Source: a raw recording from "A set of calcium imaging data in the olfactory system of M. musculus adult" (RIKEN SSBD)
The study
In vivo two-photon GCaMP imaging of sensory neuron cell bodies, their axon terminals in olfactory bulb glomeruli, and mitral/tufted (M/T) cells, comparing activity during nasal airflow and during odors at several dilutions.

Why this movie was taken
It is one of many recordings in the collection, not chosen for what it shows, and may be uneventful. A living, tracheotomized adult mouse expresses GCaMP3 (brighter when calcium rises) in M/T cells of the olfactory bulb; that these are dendrites in glomeruli is inferred. Artificial sniffing, one cycle per 0.6 s (inferred). Odor: guaiacol 1:1000 (inferred from the file label), for 12 s; onset near 55 s is inferred from other trials of the series, not recorded. Both panels show the same 326 x 24 µm strip, 0.66 µm per pixel, enlarged 3x. Top: fluorescence, lightly smoothed. Bottom: dF/F against the 48-53 s mean, 4 µm blur: black no change, red +30%, yellow +80%, white +150% or more, blue -25%, cyan -50%. 297 frames, 0.094 s apart, each the mean of 3 scans; 48.0-75.9 s of an 81 s recording. Detector offset not subtracted; no motion or bleaching correction.

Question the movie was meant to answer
Does M/T cell calcium change with the sniff cycle or around the odor period, and if so where, when and in which direction?

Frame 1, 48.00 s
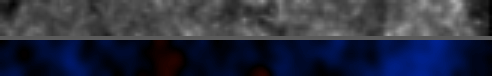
Mitral and tufted (M/T) cells are the olfactory bulb's output neurons. Each usually sends one apical dendrite into a glomerulus, where its tuft receives glutamate from the axons of sensory neurons sharing one odorant receptor, while periglomerular and short-axon cells supply local inhibition. The fine, mottled GCaMP3 texture fits dendritic neuropil, probably of several glomeruli, with the dark gaps perhaps vessels or tissue without labelled dendrites.

In other work, nasal airflow alone can drive sensory neurons, partly mechanically, and M/T cells follow the sniff cycle. Because this mouse breathes through a tracheal tube, the artificial sniff sets that rhythm. Guaiacol should then excite some glomeruli and may suppress others through inhibition, so calcium can move either way.

For now the M/T dendrites are in their pre-odor state, with no strong activation anywhere. The brightly labelled territory toward one end of the strip sits modestly below its own 48–53 s average, by roughly 10–15%, while two small patches elsewhere are slightly above theirs. The broad, coherent dip could be a trough between sniff-driven calcium rises in one glomerulus, but a small shift in focus could also produce it. One frame cannot decide; a dip recurring every 0.6 s would favour the sniff, although tissue movement locked to airflow could also repeat.

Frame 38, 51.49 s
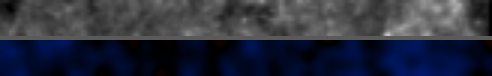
The M/T dendrites are following the artificial sniff before any odor arrives, so airflow alone is probably driving calcium in and out of them. The brightly labelled territory completes about six cycles in 3.5 s, one every 0.6 s. It swings from troughs about 10–15% below its average (48.57, 49.13, 50.36 s) to peaks up to about 15–20% above it (49.41, 50.64 s), and is now falling again. Such regular reversal argues against bleaching or lasting suppression.

The territory at the opposite end keeps the same rhythm, at about 7–8% either side of its mean, and rises and falls together with the bright one to within a frame. The two therefore share a common sniff phase. The tissue between them follows more weakly. In other work on mice, sensory axon terminals and many tufted cells lock to the sniff at rest (PMC7378796), so a shared airflow signal is expected.

The neuropil hardly shifts sideways with the rhythm (about 0.1 µm or less), so lateral movement is an unlikely cause. Airflow-locked movement in depth cannot be excluded. The unequal depth of the swings probably reflects how strongly each glomerulus receives airflow-driven input.

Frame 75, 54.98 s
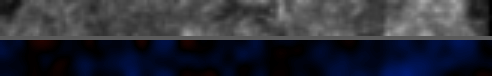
The M/T dendrites are still in their airflow-driven state, and the bright territory is running at a lower calcium level while it keeps pulsing. It peaks about 12% above its average at 52.43 s, but its next rise largely fails, reaching only about 2% below average at 52.9–53.0 s, and it then falls to about 17–18% below at 53.28–53.37 s, the deepest trough so far. Later cycles run from about 15% below to near average, so the whole swing has moved down. Over the last two seconds this territory averages about 8–9% below its earlier level, while the others average only 1–2% below theirs.

Around 53.0 s the middle rises to about 8%, just when the bright territory misses its rise, so glomeruli can change independently on a shared rhythm. Weaker sensory drive or tonic inhibition in one glomerulus could explain the decline. Neuropil texture stays much the same, so a focus shift is not needed.

The far end continues its 0.6 s cycle without such a decline. At 54.98 s the bright territory, about 5% low, has just passed a weak peak. No territory is yet activated by odor.

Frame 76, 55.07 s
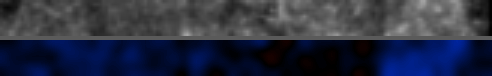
The M/T dendrites in the bright territory are losing calcium signal as one sniff cycle enters its falling phase. Within a single frame this territory goes from about 5% to about 11% below its average, with a sharp edge against its neighbour, which stays near baseline with a few spots slightly above. The far half of the strip falls weakly too, in step with it, as it has on earlier sniffs.

The timing is the expected one: 55.07 s comes about 0.5–0.6 s after the last trough at 54.50–54.60 s. Between airflow-driven bursts, sensory input probably wanes and calcium is cleared. Similar or faster drops, up to about 9% per frame, occurred on earlier sniffs, so this one needs no special explanation. Because GCaMP3 usually decays over a few hundred milliseconds, it probably smooths a still sharper cycle of activity.

Guaiacol need not be involved: its assumed onset is only now, and the dip is no deeper than those before it.

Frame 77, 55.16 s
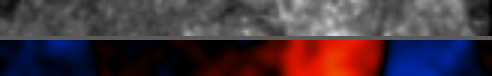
The M/T dendrites of one glomerulus have just been strongly excited, in what is probably the first response to guaiacol. Within about 0.1 s, the territory beside the brightly labelled one jumps from near baseline to roughly 30-45% above it, and the mottled neuropil itself brightens. The active stretch is about 65 µm wide, a plausible glomerulus cross-section, and it rises nearly as a whole, as expected if its tufts share input from one receptor type. Glutamate from sensory axons, probably amplified by tufted cells, would open NMDA and voltage-gated channels and admit calcium.

The bright territory stays about 15% low right up to the shared border, so neither movement nor a global brightness change explains the jump. Its dip began before the neighbour fired, so lateral inhibition is not needed to explain it. The middle of the strip rises only faintly. The timing fits odor arriving with a sniff, but a single frame cannot exclude an unusually strong airflow response; persistence or growth over later sniffs would favour guaiacol.

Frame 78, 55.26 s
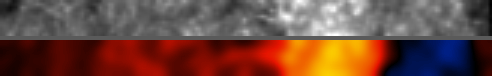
The excited glomerulus is still loading calcium, and M/T dendrites across much of the strip are now joining it. Its rise above average roughly doubles within one frame, to about 50–75%, and is largest in its interior. Continued glutamate release and dendritic depolarization could explain this, but GCaMP3 also lags calcium, so part of the climb may report spikes already fired.

The middle rises to about 15–20% above average, and the far end swings from about 5% below to 8% above. The strongest territory therefore led by about 0.1 s, perhaps because its receptors bind guaiacol best and reach threshold earlier. The middle already exceeds any airflow swing it showed before odor, by about twofold, so it is probably responding to guaiacol. The far end only matches its ordinary airflow peak, although it reaches that level about 0.1–0.2 s early in the cycle.

The bright territory remains about 6% below average beside its most active neighbour, which argues against scattered light. This is where its airflow trough falls on every sniff, so neither inhibition nor an odor lag is needed yet to explain it.

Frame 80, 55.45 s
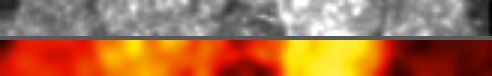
Guaiacol is probably now recruiting several glomeruli within one sniff, each with its own delay. The first to respond climbs to about 85-95% above average by 55.35 s and then hardly changes, as if calcium entry and removal were briefly balanced, or GCaMP3 were catching up with a burst already ending. Meanwhile M/T dendrites in the middle territory rise from about 15-20% to 50-75%, and those at the far end reach about 30%. These steady climbs exceed the earlier airflow swings, so they no longer look like an ordinary inhalation phase. Receptors with lower affinity for guaiacol could reach threshold later as odor builds up in the nose.

A darker gap between the two strongest territories stays only weakly raised, which argues for separate glomeruli rather than a spreading wave.

The originally brightest territory goes from about 5-10% below to 10-15% above average. Its dip therefore was not lasting suppression, though this rise remains compatible with a late airflow phase.

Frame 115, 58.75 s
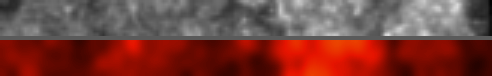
Guaiacol is driving the M/T dendrites in separate bursts, one per sniff, and the bursts are already shrinking. The first responding glomerulus peaks near 90% above average at 55.45 s, about 100% at 55.92 s and 85% at 56.58 s, then about 65–75% on the next three sniffs. Between peaks it falls back, at first only to about 60%, later to 30–35%, because calcium and GCaMP3 clear incompletely. A volley every 0.6 s fits fresh odor drawn in by each inhalation and a response far larger than the earlier airflow swings.

The middle territory peaks at about 60%, 73% and 69%, then drops to about 50%, 40% and 33%. The far end builds to about 45–48% on the second and third sniffs and settles near 30%. The originally brightest territory builds to about 40% over the same sniffs and still reaches nearly 30% at 58.56 s, about 0.16 s behind its neighbour within each sniff. It is excited late and weakly, not suppressed.

Because peak is compared with peak, the decline is real. In other work, habituation of glomerular responses came mainly from adaptation of sensory neurons (PMC4585128); depression of glutamate release or presynaptic inhibition could also contribute here.

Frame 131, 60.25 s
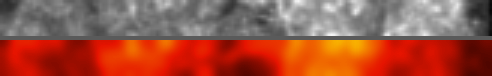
The M/T dendrites keep pulsing with the artificial sniff on a raised calcium level, as expected if each inhalation brings a fresh volley of guaiacol-driven sensory input. The first responding glomerulus rises from about 30% to 60–65% above average at 58.93 s, and peaks again near 60% at 59.59 and 60.16 s, every 0.6 s. Its lows stay near 27–30%, probably because GCaMP3 and calcium do not clear fully between sniffs.

At 59.50 s this glomerulus is high while the originally brightest territory is down to about 10%; by 59.78 s the first has fallen and the second holds about 25%. This territory follows by about 0.16 s on each sniff, and the far end by about 0.1 s. Before odor all three peaked together, so guaiacol has pulled the first glomerulus earlier in the sniff and the brightest one later. Shared movement cannot produce such opposite shifts.

Successive peaks of the first glomerulus now differ by only a few percent, and the middle holds about 25–35%. The steep early adaptation has therefore slowed, while the brightest territory keeps peaks near 28–30%.

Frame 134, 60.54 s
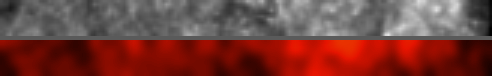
The M/T dendrites are in the falling phase of one sniff, as sensory drive probably wanes and calcium is cleared. The first responding glomerulus drops from about 55–65% above average to 45–50% in the next frame and roughly 30% by 60.44 s, then nearly levels off. The middle falls from about 40% to 15%, and the far end from nearly 30% to about 10%. Halving within 0.2–0.3 s is near the fast limit expected for GCaMP3, so this drop probably follows the indicator as much as calcium itself.

The originally brightest territory instead holds at 25–30% through 60.35 s and slips only to about 20%. That high comes about 0.6 s after its high at 59.78 s, which strengthens the case for a sniff-locked lag and argues against shared movement.

Even now most tissue stays above its pre-odor mean, whereas earlier troughs went below it. Guaiacol has therefore probably raised the calcium floor as well as the peaks, with no suppression visible.

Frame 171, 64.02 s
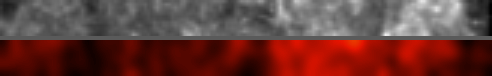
The M/T dendrites of the first responding glomerulus fire a calcium burst on each of the six sniffs since the last note, so guaiacol is still driving them. Peaks ease slowly, from about 60% above the pre-odor mean at 60.72 s to 52% at 63.74 s, and the lows between them settle from about 27% to 20–24%. The floor and the peaks sink together, which fits gradual adaptation of sensory neurons or reduced glutamate release on top of the steep early loss. Residual calcium and slow GCaMP3 decay probably keep the floor raised.

The middle territory is less regular. It peaks at about 20–25% on most sniffs, reaches 31% at 62.14 s, then weakens to about 17% by 63.83 s. The far end fades steadily, from peaks near 23% to 14%.

The originally brightest territory behaves differently: its peaks rise to about 30% at 61.48 and 62.14 s, and it is still near 18% at 64.02 s, always trailing its neighbour by about 0.16 s. Its weaker drive has therefore faded later than the others. No territory shows sustained suppression.

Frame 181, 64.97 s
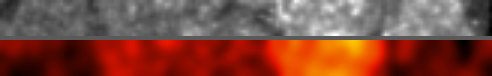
The M/T dendrites pass through one complete sniff-driven calcium cycle and into the next, so guaiacol input probably still arrives in pulses almost 10 s after the response began. The first responding glomerulus climbs from about 20–25% above its pre-odor mean to nearly 50% at 64.31–64.40 s, falls to roughly 20% by 64.68 s, then rebounds to 50–55% at 64.97 s. This spacing fits the 0.6 s cycle.

Set against the first two odor sniffs, this glomerulus has lost about half of its initial 90–100%, whereas the middle territory now reaches only 10–20%, against 60–75% at first. Unequal loss suggests adaptation specific to each receptor type or glomerular circuit, rather than bleaching or uniformly weaker odor delivery.

The originally brightest territory is down to about 6% at 64.31 s and recovers to 15–20% as its neighbour falls, preserving their lag. A brief dip at the far end lies mainly in the dim gap; it falls at the low phase of the sniff there and reverses, so it does not show lasting inhibition.

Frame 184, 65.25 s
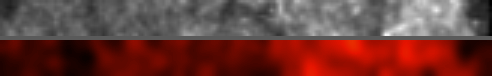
The M/T dendrites of two neighbouring glomeruli are exchanging activity within a single sniff, which shows their lag clearly. The first responding glomerulus falls from 50–55% above its pre-odor mean to about 45% at 65.06 s, 35% at 65.15 s and just under 25% now. The originally brightest territory rises over the same frames, from about 12% to 20–25% at 65.06 s, then holds near 25%. Bright spots in the neuropil keep their positions, so sideways movement is an unlikely cause.

The later glomerulus probably receives weaker or slower guaiacol input and reaches threshold later in each inhalation. Release from its neighbour's inhibition is also possible, because slow GCaMP3 can stay bright after firing has stopped.

The middle territory and the far end drift down to about 5–12%. The first glomerulus returns to its floor of about 20–25%, so drive probably persists and no suppression follows the burst.

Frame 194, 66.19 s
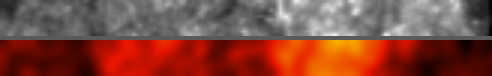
The M/T dendrites of the first responding glomerulus follow two consecutive sniffs, so guaiacol-driven input probably persists about 11 s after the response began. Their signal falls to about 20% above the pre-odor mean, climbs to about 50% at 65.53 s, sinks to 20% by 65.91 s, then regains about 50%. The 0.66 s between peaks fits the sniff cycle within one frame, and the peaks show almost no further loss since 64.97 s.

The originally brightest territory falls to about 12% during the first rise, returns to 22% at 65.72 s as its neighbour declines, then fades again. This near-alternation repeats across both sniffs; slower sensory input or lateral inhibition could produce it.

The middle territory barely responds to the first sniff, reaching about 13%, but jumps from about 8% to 25% with the second. Its M/T dendrites may now sit near threshold, where small differences in odor delivery or inhibition matter. Its weakening is therefore partly intermittent, not simply progressive adaptation.

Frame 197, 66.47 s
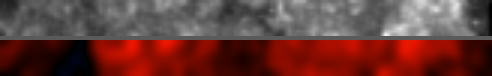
The M/T dendrites of three glomeruli now peak one after another within a single sniff. The first responding glomerulus is already falling, from about 50% above its pre-odor mean to about 40%, then 30%, and now just under 20%. The middle territory rises slightly further, to about 30–35% at 66.29 s, before easing to about 20%. The originally brightest territory climbs from about 10% to 25% at 66.38 s and has only begun to slip.

This order matches the first odor sniff, so each glomerulus probably keeps its own latency, set by how strongly its receptors bind guaiacol, how quickly odor reaches its sensory neurons, and local inhibition. Differences of about 0.1 s are at the frame limit, so the middle's exact lag on one sniff is uncertain.

The middle's rise lasts several frames, which confirms it as a real response and not noise, so its sensory input can still drive M/T cells. The dim gap near the far end falls just below baseline in one frame only, too small and brief to show suppression.

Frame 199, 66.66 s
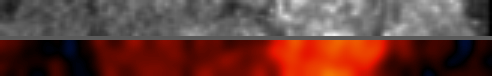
The M/T dendrites of the first responding glomerulus have just been excited by another sniff, about 11.5 s after the response began and probably near the end of guaiacol delivery. Their signal stays near 20% above the pre-odor mean until 66.57 s, then jumps to about 40% across the whole territory within one frame. The preceding fall took about 0.3 s, so onset is faster than decay, as expected when a synchronized sensory volley triggers a dendritic burst that calcium clearance and GCaMP3 then outlast.

The originally brightest territory is in its trough, dropping from about 20% to 11% and then 6%. That fall began before its neighbour rose, so this burst cannot have started it through lateral inhibition. The middle drifts to 10–15% and has not joined.

The dim gap near the far end dips below baseline by up to roughly 8% at 66.57 s and is already recovering. This is the low phase of the sniff in that half of the strip, and it dips there on other cycles too, so it probably marks waning airflow or odor drive, not inhibition.

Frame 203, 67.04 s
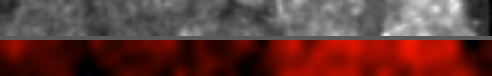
The M/T dendrites of two neighbouring glomeruli complete another lagged sniff response, with guaiacol probably still present but close to its assumed end near 67 s. The first responding glomerulus peaks at about 50% above its pre-odor mean at 66.76 s, 0.57 s after its last peak, and falls to just over 20% by 67.04 s. Its near-undiminished peak suggests that sensory drive has changed little over these sniffs.

The originally brightest territory stays near 6% until 66.76 s, then climbs over three frames to 20–25%. This rise begins while its neighbour is still near 40%, and it is more gradual than the neighbour's jump, which favours slower or less synchronous sensory input. Release from inhibition remains possible, because GCaMP3 outlasts firing.

The middle territory holds near 15%, then sinks to 5–10% without a clear burst, so its M/T cells largely skip this sniff, fitting intermittent recruitment. The dim gap returns to about baseline, arguing against lasting suppression there.

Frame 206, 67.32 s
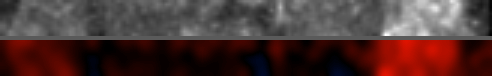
The M/T dendrites of the first responding glomerulus have probably just lost their guaiacol drive. Their signal falls from about 25% above the pre-odor mean to 15%, then 5–10%, and is now near baseline, below the floor they kept through most of the odor period. Their last burst began at 66.66 s, so another was due by about 67.3 s, yet none appears. A missed volley together with a collapsing floor fits odor ending near 67 s, with calcium and GCaMP3 decaying unopposed. One skipped or delayed sniff remains possible.

The originally brightest territory instead slips to 15–20%, then regains about 25% across its whole width, at a phase when it was previously in its trough. Residual odor, an airflow response or release from its silent neighbour's inhibition could explain this. The far end also rises to 10–15%, so input probably has not stopped everywhere. The middle drifts to near baseline; small dips below it are too weak to show suppression.

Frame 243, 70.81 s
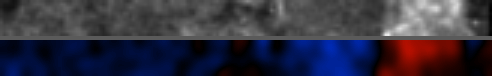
The M/T dendrites of the first responding glomerulus have stopped bursting and fallen below their resting calcium level, a true post-odor undershoot. Their signal drops to about 7% below baseline by 67.89 s, then stays 10–14% low and nearly flat for almost 3 s. No hidden peaks interrupt it: even the small airflow swing of about 4% seen before odor has shrunk to about 1%. Adapted sensory neurons giving weaker airflow drive, persistent local inhibition or M/T afterhyperpolarization could cause this.

The originally brightest territory does the opposite. It keeps pulsing every 0.6 s, and its peaks grow to about 32% on the first sniffs after odor, above the 22–25% of the last odor sniffs, before easing to 25% at 70.53 s. Release from a silenced neighbour's inhibition, residual odor or rebound firing could raise it. The far end also keeps its airflow rhythm, while the middle lies flat, a few percent low.

A thin process bordering the first glomerulus brightens from about 67.7 s, peaks near 20% at 68.45 s and fades by 70.3 s, probably a dendrite with its own after-response. Repeat trials show all three changes, so chance focus drift is unlikely.

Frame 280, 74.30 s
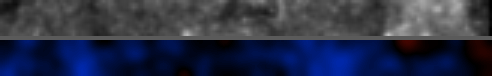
The M/T dendrites of the originally brightest territory are losing their post-odor elevation while they continue to follow each sniff, about 6–7 s after guaiacol probably ended. Their peaks hold at about 19–23% above the pre-odor mean to 72.3 s, fall to about 8–12% at 72.8–73.5 s and reach only 7% at 74.11 s. The troughs sink alongside, from about 5–10% above to 5% below. The swings shrink only modestly, so it is mainly the underlying level that decays. GCaMP3 decay is far too fast to account for seconds of elevation; clearing of residual odor, fading rebound firing or returning inhibition could.

The far end keeps its airflow rhythm in step with the bright territory, within about a frame, as it did before odor. The first responding glomerulus instead stays 8–13% below baseline with almost no sniff modulation, although airflow clearly still reaches its neighbours. Weaker airflow drive through adapted sensory neurons, or prolonged local inhibition, therefore remains plausible. The middle sits only about 3–5% low and the far end averages slightly below baseline, a broad deficit that mild bleaching could explain, but not the larger loss in the first glomerulus.

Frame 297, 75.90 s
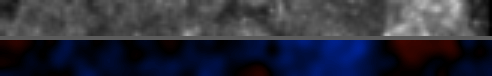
The M/T dendrites of the originally brightest territory have returned to an airflow rhythm around their pre-odor level. They peak about 3–5% above it near 74.77, 75.24 and 75.90 s and fall about 7–8% below it at 74.39, 75.05 and 75.62 s, one cycle per 0.6 s. Ordinary airflow drive therefore persists. The far end pulses with them to within a frame, with lows near 11% below baseline, as both territories did before odor. The lag that guaiacol imposed between the bright glomerulus and the rest has thus largely disappeared with the odor.

The first responding glomerulus stays roughly 8–13% low throughout and is only faintly modulated by the sniff, about a third as strongly as before odor. This favours a sustained loss of drive or prolonged inhibition confined to that glomerulus. In other trials it starts from a normal level and undershoots again, so permanent bleaching is an unlikely cause.

The middle remains about 3–5% low, where slow drift or mild bleaching could contribute. The odor-driven pattern has ended, but baseline has not recovered everywhere.

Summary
M/T cell dendrites collect sensory input in glomeruli, each probably served by one receptor type, and local interneurons shape their output. Before odor (48.00–55.07 s) the dendrites already followed the artificial sniff, with calcium swings every 0.6 s that were largest in the brightly labelled territory and the far end, and in phase across the strip. At 55.16 s one glomerulus rose abruptly, peaking near 90% and 100% above its pre-odor mean on the first two sniffs. The middle and far end followed within about 0.1–0.2 s, and the originally brightest territory rose last and weakly.

The first glomerulus then fired about 20 calcium bursts, one per sniff, on a raised floor. Its peaks fell steeply to about 65–70% by the fifth sniff and slowly to about 50% by 66.76 s; the middle lost more and responded intermittently. Around 67.3 s an expected burst failed and the first glomerulus fell about 10% below baseline, almost without sniff modulation, to 75.90 s. The brightest territory instead pulsed to about 32% just after odor and returned to its pre-odor rhythm by about 74–75 s.

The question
Yes to both parts. M/T calcium follows the sniff cycle throughout, near 1.67 cycles per second: before odor by about 7–9% either side of the mean in the bright territory and far end and about 4% in the future responder; during odor by about 15% in the responder. The odor-period change is mainly excitation, led by one glomerulus about 65 µm wide, from 55.16 s to about 67.3 s, assuming guaiacol arrived near 55 s. Afterward calcium moves both ways: down in the first glomerulus, up for about 6 s in its neighbour.

Three repeat trials show the same rhythm, onset order, shrinking bursts and opposite after-responses. Sideways movement is too small to explain them; movement in depth cannot be excluded, and sniff and valve times were not recorded, so the causes remain inferred.

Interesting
1. Guaiacol shifts sniff phase in opposite directions. Territories that peaked together before odor separate: the first glomerulus moves about 0.09 s earlier and the brightest about 0.08 s later, giving a 0.16–0.20 s lag. Receptor affinity, odor access or inhibition could set this. Confidence in the shift is high, in its cause low. Varying concentration, imaging sensory terminals alongside M/T dendrites and blocking GABA receptors would help separate these.

2. The middle territory loses most of its response, from about 70% to 12–20%, then partly regains it on one sniff (66.19–66.47 s). Its M/T cells may sit near threshold after receptor adaptation, the main source of glomerular habituation in other work (PMC4585128), or reduced glutamate release. Confidence is moderate. A glutamate sensor with recorded airflow would test this.

3. After odor, the first glomerulus falls below baseline and nearly loses its airflow rhythm, while its neighbour and a thin process on its border rise. Adapted sensory neurons or prolonged inhibition could act in the first; disinhibition, lingering odor or rebound in the others. Confidence in the divergence is high, because it recurs in repeats and the first glomerulus starts each trial at a similar level, which argues against bleaching; confidence in mechanism is low. Blank-odor trials, a calcium-insensitive reference dye and stopping airflow after odor would test it.

